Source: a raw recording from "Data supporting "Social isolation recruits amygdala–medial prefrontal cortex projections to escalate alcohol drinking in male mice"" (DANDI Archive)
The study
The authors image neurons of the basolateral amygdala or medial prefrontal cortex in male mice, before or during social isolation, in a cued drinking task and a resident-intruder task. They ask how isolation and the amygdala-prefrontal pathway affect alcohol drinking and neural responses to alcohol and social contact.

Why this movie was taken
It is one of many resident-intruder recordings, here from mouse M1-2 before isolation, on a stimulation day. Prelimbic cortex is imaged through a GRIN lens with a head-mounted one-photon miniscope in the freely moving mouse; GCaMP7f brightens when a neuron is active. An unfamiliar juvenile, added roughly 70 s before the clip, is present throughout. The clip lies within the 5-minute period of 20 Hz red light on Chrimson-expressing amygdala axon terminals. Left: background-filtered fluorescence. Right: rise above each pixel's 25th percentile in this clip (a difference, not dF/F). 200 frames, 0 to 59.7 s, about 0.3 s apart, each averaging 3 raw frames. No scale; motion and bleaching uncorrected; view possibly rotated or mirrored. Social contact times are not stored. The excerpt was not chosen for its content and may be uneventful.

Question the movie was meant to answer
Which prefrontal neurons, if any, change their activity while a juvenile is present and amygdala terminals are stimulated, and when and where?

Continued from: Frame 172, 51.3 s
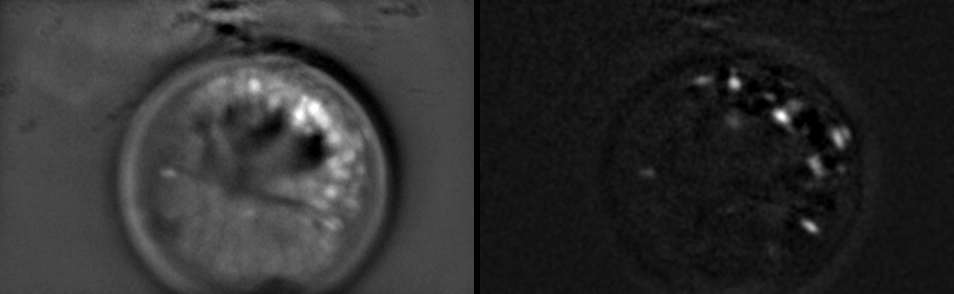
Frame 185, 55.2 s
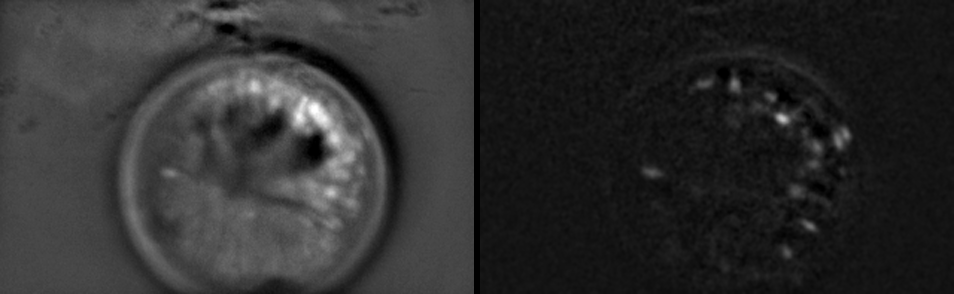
Prelimbic activity is waning in most leading neurons while a few separated cells join nearly together. The strongest cell on the inner side of the band peaks near 51.6 s and dims slowly but still leads at 55.2 s, and the compact lens-edge cell and the lower band cell decline too. These falls over several seconds could be thinning firing or slow clearance. Between 51.9 and 52.5 s, a cell on the inner side of the band, another beyond its lower end and a faint one near the central vessel all appear. The first two are still raised at 55.2 s, while the central one barely clears the background and fades sooner. Such close onsets could reflect a shared input, but three cells are few enough for chance. One fading band cell is partly replaced by its touching neighbour, visible from 53.4 s and clearer by 55.2 s.

The isolated cell opposite brightens abruptly at 55.2 s. Rim edges return then, but similar edges at 53.4 s left it faint, so a fresh burst is likelier, though not secure from one frame.

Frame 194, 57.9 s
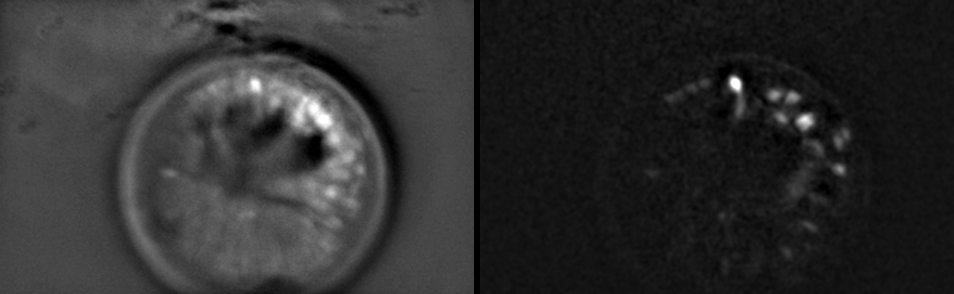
Prelimbic activity is moving into a fresh cluster along the dense band as the previous leader winds down. A lens-edge neuron, weakly raised at 55.2 s, climbs from 55.5 s to very bright by 56.4 s and stays there to 57.9 s, so it is probably firing repeatedly. Beside the dimming former leader, a neighbour is faint at 56.4 s and strong by 57.6 s. Toward the lens edge, a weakly active cell brightens by 57.0 s and the cell next to it follows by 57.6 s, when another farther along the band also emerges. The lower cells and the isolated opposite cell fade.

These onsets, spread over about 2 s under unchanged drive, could come from shared excitation shaped by local circuitry, but chance grouping remains as plausible.

The lens-edge cell's tail strengthens together with its soma and persists as the rim arc weakens. It lies on the site of the elongated neuron that was bright near 33 s while this soma was quiet, so the tail is at least partly that separate cell becoming active again. A dendrite could add to it. The broad inner haze from 57.0 s is very weak and may be out-of-focus activity.

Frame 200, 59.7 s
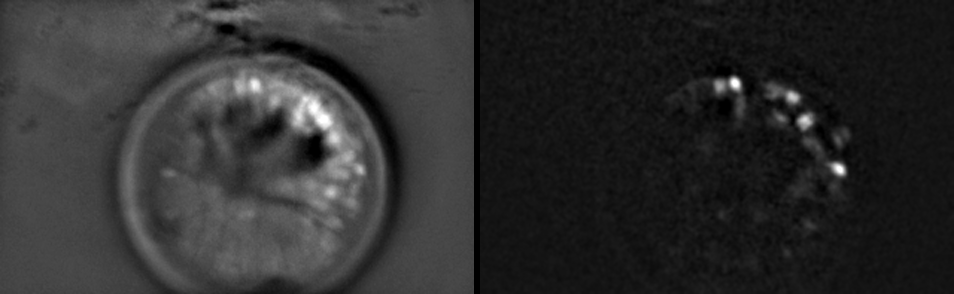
Prelimbic activity is still being handed between neighbours as the clip ends. The cell farther along the dense band, just emerging at 57.3 to 57.6 s, is still climbing at 59.7 s and is among the brightest, so repeated spikes are probably accumulating calcium. It sits where the lens-edge leader of about 25 to 38 s lay, so the same neuron has probably become active again. The lens-edge neuron at the other end of the band remains very bright but eases after about 58.5 s. The cell beside it is barely evident at 58.8 s, appears at 59.1 s and is distinct by 59.4 s, consistent with a new burst. The former leader's neighbour holds, while one of the pair nearer the lens edge fades and its partner strengthens.

The inner haze shifts shape and fades, so displacement may contribute as well as out-of-focus calcium. The tail weakens as its soma eases, compatible with a dendrite, but its site has also been active alone, so a separate cell remains likelier.

Across the minute, small, changing subsets were active under unchanged drive. Without an unstimulated period or contact times, neither the amygdala input nor the juvenile can be assigned as the cause.

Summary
Prelimbic neurons fire in bursts; calcium enters, GCaMP7f brightens, and the signal decays as calcium is cleared. In other work, amygdala axons excite prelimbic pyramidal cells and also recruit local inhibition (PMC4804386). Here, small subsets took turns while the 20 Hz drive continued. Two strong cells and a neighbour were active at 0 s and waned over the first 7 to 10 s. Different neurons rose from 4 to 15.6 s, including a probable overlapping cell at one of the first sites, and weaker neighbours were active as leaders declined at 19.2 s. Loose groups joined near 27 to 30, 42 to 43.5, 52 and 56 to 59 s. Around 35 to 37 s one dense-band neuron held its peak, while a lens-edge neuron was already falling slowly from a peak near 29.7 s. Activity then passed along the densely labelled band, with scattered cells joining elsewhere, and several band cells remained active at 59.7 s. Transients typically took about 4 s to halve, far slower than GCaMP7f itself (PMC10060165); recordings without stimulation show similar decays, so slow falls may mean continued firing or slow clearance. Field-wide changes at 36.9 and 37.2 s probably reflect illumination or gain (about +25% then -27%), because areas without neurons changed too. Edged changes around vessels and the rim reflect displacement.

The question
The movie answers this partly. It shows which neurons fluctuate, roughly when and where: mostly single cells in the dense band beside the lens edge, with occasional isolated cells elsewhere. The frames at 0, 19.2, 36.6, 43.5 and 59.7 s show different combinations active. It does not show what caused them. After the first seconds, onsets were no more clustered than chance, so the groups are not evidence of a shared drive. The juvenile and terminal drive were both present throughout, contact times are missing, and there is no unstimulated period. The same mouse without stimulation, after isolation, also shows changing small subsets, so this pattern does not require the drive, although isolation differs too. No cell is securely inhibited: fading may be a return to its low level, and dark gaps may come from displacement or filtering. Cell identities across frames are also provisional.

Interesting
1. Some sites appear active repeatedly: a lens-edge site at 36.6 and 59.7 s, and a dense-band site at 0, 19.2 and 59.7 s. The sites are fairly secure, but cell identity is not: the dense-band peak shifted between 0 and 13 s, as two overlapping cells would do. Motion-correct, separate the overlapping cells and test whether groups recur beyond chance across the session.

2. Close neighbours often became active seconds apart under constant drive (for example 14.7 to 17.4 and 56.4 to 59.4 s). Local inhibition, adaptation or separate inputs could stagger them. The staggering is fairly secure; the mechanism is a guess, and overlapping light could contribute. Two-photon imaging with interneuron silencing, compared with light-off periods, would test it.

3. One lens-edge neuron's tail brightened with its soma near 57 s and weakened with it near 59.7 s, which looks like dendritic calcium. The same site was brighter near 33 s while that soma was quiet, so a separate elongated neuron is likelier. Confidence is moderate. Separating the two sources across the session, then higher-resolution imaging of sparsely labelled cells, could decide.

